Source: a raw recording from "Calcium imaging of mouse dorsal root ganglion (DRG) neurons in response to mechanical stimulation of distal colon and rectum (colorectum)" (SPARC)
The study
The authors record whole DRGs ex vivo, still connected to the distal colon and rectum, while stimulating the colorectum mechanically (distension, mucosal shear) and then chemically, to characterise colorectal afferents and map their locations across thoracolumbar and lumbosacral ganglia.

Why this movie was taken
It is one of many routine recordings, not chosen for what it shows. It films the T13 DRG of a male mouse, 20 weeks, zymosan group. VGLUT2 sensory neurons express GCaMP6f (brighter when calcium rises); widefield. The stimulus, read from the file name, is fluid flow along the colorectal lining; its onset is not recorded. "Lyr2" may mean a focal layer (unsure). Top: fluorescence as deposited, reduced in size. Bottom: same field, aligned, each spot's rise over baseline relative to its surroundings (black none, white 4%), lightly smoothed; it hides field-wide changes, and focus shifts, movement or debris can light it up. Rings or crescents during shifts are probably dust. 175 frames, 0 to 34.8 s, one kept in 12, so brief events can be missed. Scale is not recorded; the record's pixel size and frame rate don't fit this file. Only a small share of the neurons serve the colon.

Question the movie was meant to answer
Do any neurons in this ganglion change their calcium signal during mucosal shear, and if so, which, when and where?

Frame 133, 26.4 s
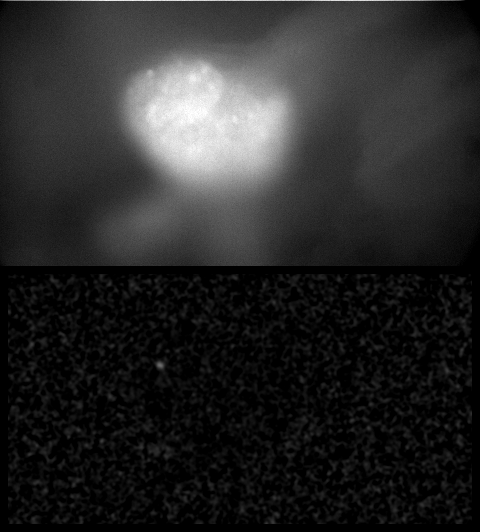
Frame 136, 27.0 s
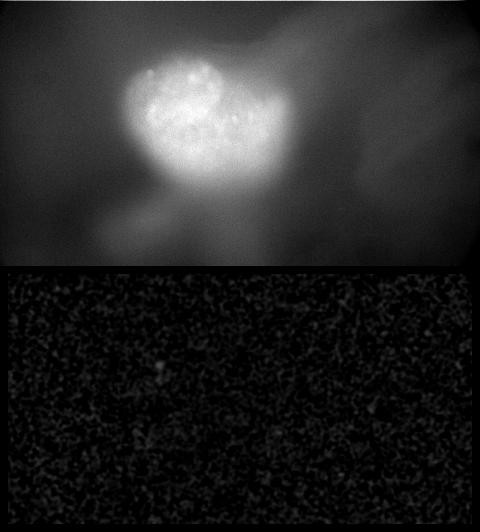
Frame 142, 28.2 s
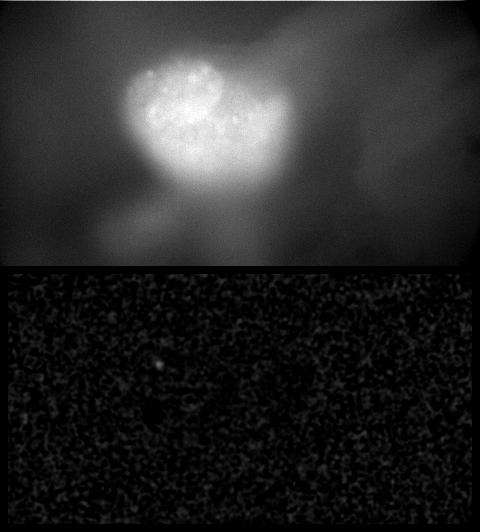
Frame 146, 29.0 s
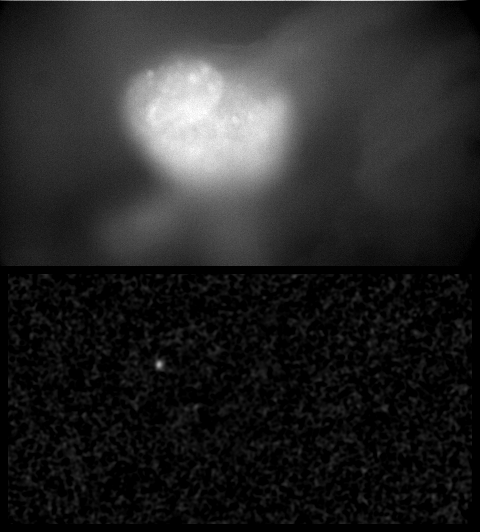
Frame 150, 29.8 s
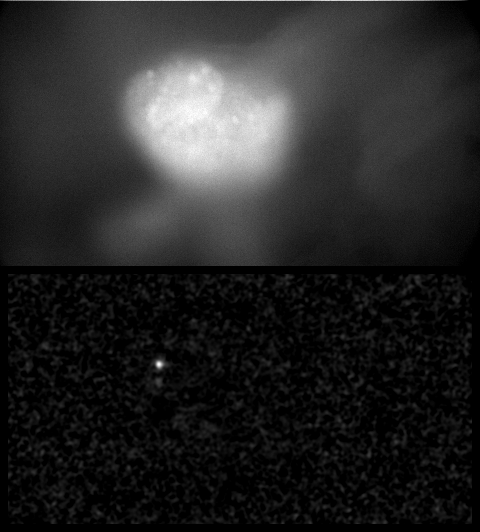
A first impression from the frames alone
The strongest activity comes at the end of the movie and surrounds the presumed end of flow. Seen: from 15 to 26 s there are only weak signals, then the outer-flank cell (from 26.2 s), the deep disc (from 30.2 s) and the edge cell (about 32 s) become active in turn. The notes record a small tissue step at 27.2 s, opposite to one at 5.2 s. Inference: if these steps bracket flow, the pattern could be an off response, release from inhibition during flow, or after-discharge in sensitised endings. A caution is that the first cell starts about 1 s before the step, so the step did not trigger it. Flow would have to slow before the tissue moves, or the timing is chance.

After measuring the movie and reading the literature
Late nerve-cell signals near presumed end of flow
In a mouse sensory ganglion wired to the colon, two nerve cells truly brighten in the last nine seconds of a fluid-flow test, but the first starts about a second before the tissue jolt that may mark the flow stopping, and five other recordings show no surplus of late starts, so a response to flow ending is not shown.

The question is whether colon-connected sensory neurons of this T13 ganglion become active because luminal flow ends. The tests that would decide it, a valve log and a no-flow control, do not exist here; and the one count I could make across films came out against a general late surge.

The late activity itself is real at two of the three named sites. A small flank soma is flat from 15 to 25 s, rises from 26.0-26.2 s and peaks 5% over baseline at 29.8 s. A broad, probably out-of-focus disc rises from about 30 s to 2.6%. Random ganglion spots almost never exceed 0.7%, and a spatial movement-and-focus model predicts nearly none of either rise. The upper-edge spot follows slow tissue drift in both shear films and should not be counted with confidence. Traces were taken from the deposited images, so the smoothed lower panel did not create these events. But only one frame in twelve is kept, so brief earlier firing is undercounted, and exact onset shifts by up to 2 s with threshold for the slow disc.

The two tissue steps probably come from the stimulus programme: another shear film of this ganglion steps in the same kept frames, 5.2 and 27.2 s, and the source group drives the valves from the acquisition program. That they mark flow on and off is inference. If the two films were one trial seen by two cameras, this agreement would not be independent; shared signals argue against that. Repeated uniform dimming at 27-33 s, as if stray light were blocked, does not explain the cells.

The timing does not favour an off response. The flank cell starts about 1 s before the step. A different cell in the second film also starts 0.4-0.6 s before it and climbs to 14.5%, while the main film's cells stay flat there. Flank firing was absent before and during flow, against release and after-discharge.

With one detector on all six films, 4 of 6 onsets here fall after 26 s (1.5 expected), but only 9 of 43 in the other five (about 11 expected), including 2 of 9 and 1 of 8 in the other shear films. The near-coincidence of two late cells is striking only if chosen beforehand. I therefore favour sparse firing that fell late in this film (about 55%) over a programme-linked event late in flow (about 28%) or a true flow-end response (about 8%).

The nearest paper, PMC7991386, already reports sparse low-rate shear firing in this preparation; its 2019 predecessor does too. What is left as new is an unproven timing in one recording.

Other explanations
- Recruitment by a programme-linked event late in flow (valve or pressure change, gut contraction), about 28%. For: steps fall in the same kept frames (5.2, 27.2 s) in 2 of 2 T13 shear films; one silent cell in each begins 0.4-1.2 s before the second step. Against: different cells; post-hoc pair; no late excess in Lyr1 (2 of 9) or S1 (1 of 8).
- True off response, release from inhibition, or after-discharge, about 8%. For: deep disc follows the step by 2.4-4.2 s; activity outlasts it. Against: leading cell precedes the step in 2 of 2 T13 films; after-discharge needs firing during flow but the flank was flat from 5.2 to 26 s; release needs firing before flow, but both cells were near baseline at 0-4.8 s.
- Movement, focus or illumination, about 5% for flank and deep, about 50% for the edge spot. For: edge tracks drift in 2 of 2 shear films and sits higher before the first movement in 2 of 2 T13 distension films. Against: spatial movement model and random spots.
- Operator disturbance, about 4%. For: field dims repeatedly at 27-33 s. Against: starts after the flank cell; absent in Lyr1.

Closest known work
- PMC7991386 (opened; nearest): same preparation, indicator and stimulus, with sparse, low-rate shear-evoked spikes. Differs: no timing relative to flow end in the text read. Left as new: only the unproven timing in one film.
- PMC6513768 (opened, passages and Results/part of Discussion): 791 lumbosacral afferents, shear 20-30 mL/min, a few spikes per seconds-long threshold stimulus, transients back to baseline in 1-2 s. Differs: L5-S1 ganglia; no off response or after-discharge in the passages read.
- PMC11017743 (opened, passages): spontaneous transients in inflamed-mouse DRG in vivo, silenced by nerve lidocaine; supports ongoing firing. Differs: somatic, L4, GCaMP6s.
- PMC12140901 (not opened, search abstract only): clustered firing of adjacent DRG neurons triggered by vessel movement after nerve injury. Differs: injury; cells here are not adjacent.

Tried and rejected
- First trace extraction used a panel offset wrong by 8 px and found almost nothing at the flank and edge; corrected in a check, where the same measure finds them.
- My earlier leaning to a stimulus-linked event (45%), based on near-coincident starts in main and Lyr1: lowered after the one-detector count over six movies.
- Stray-light loss as cause of the local rises: rejected.
- Whole-tissue movement or focus: rejected for flank and deep by the spatial fit, not for the edge.
- Lyr1 and Lyr2 shear being one trial seen by two cameras: not favoured (no zero-lag jitter peak, no shared dips, no shared clear transients), not excluded. If true, the matching step times and edge spot would not be independent repeats.
- Literature searches for visceral off responses or post-stimulus discharge gave no match.

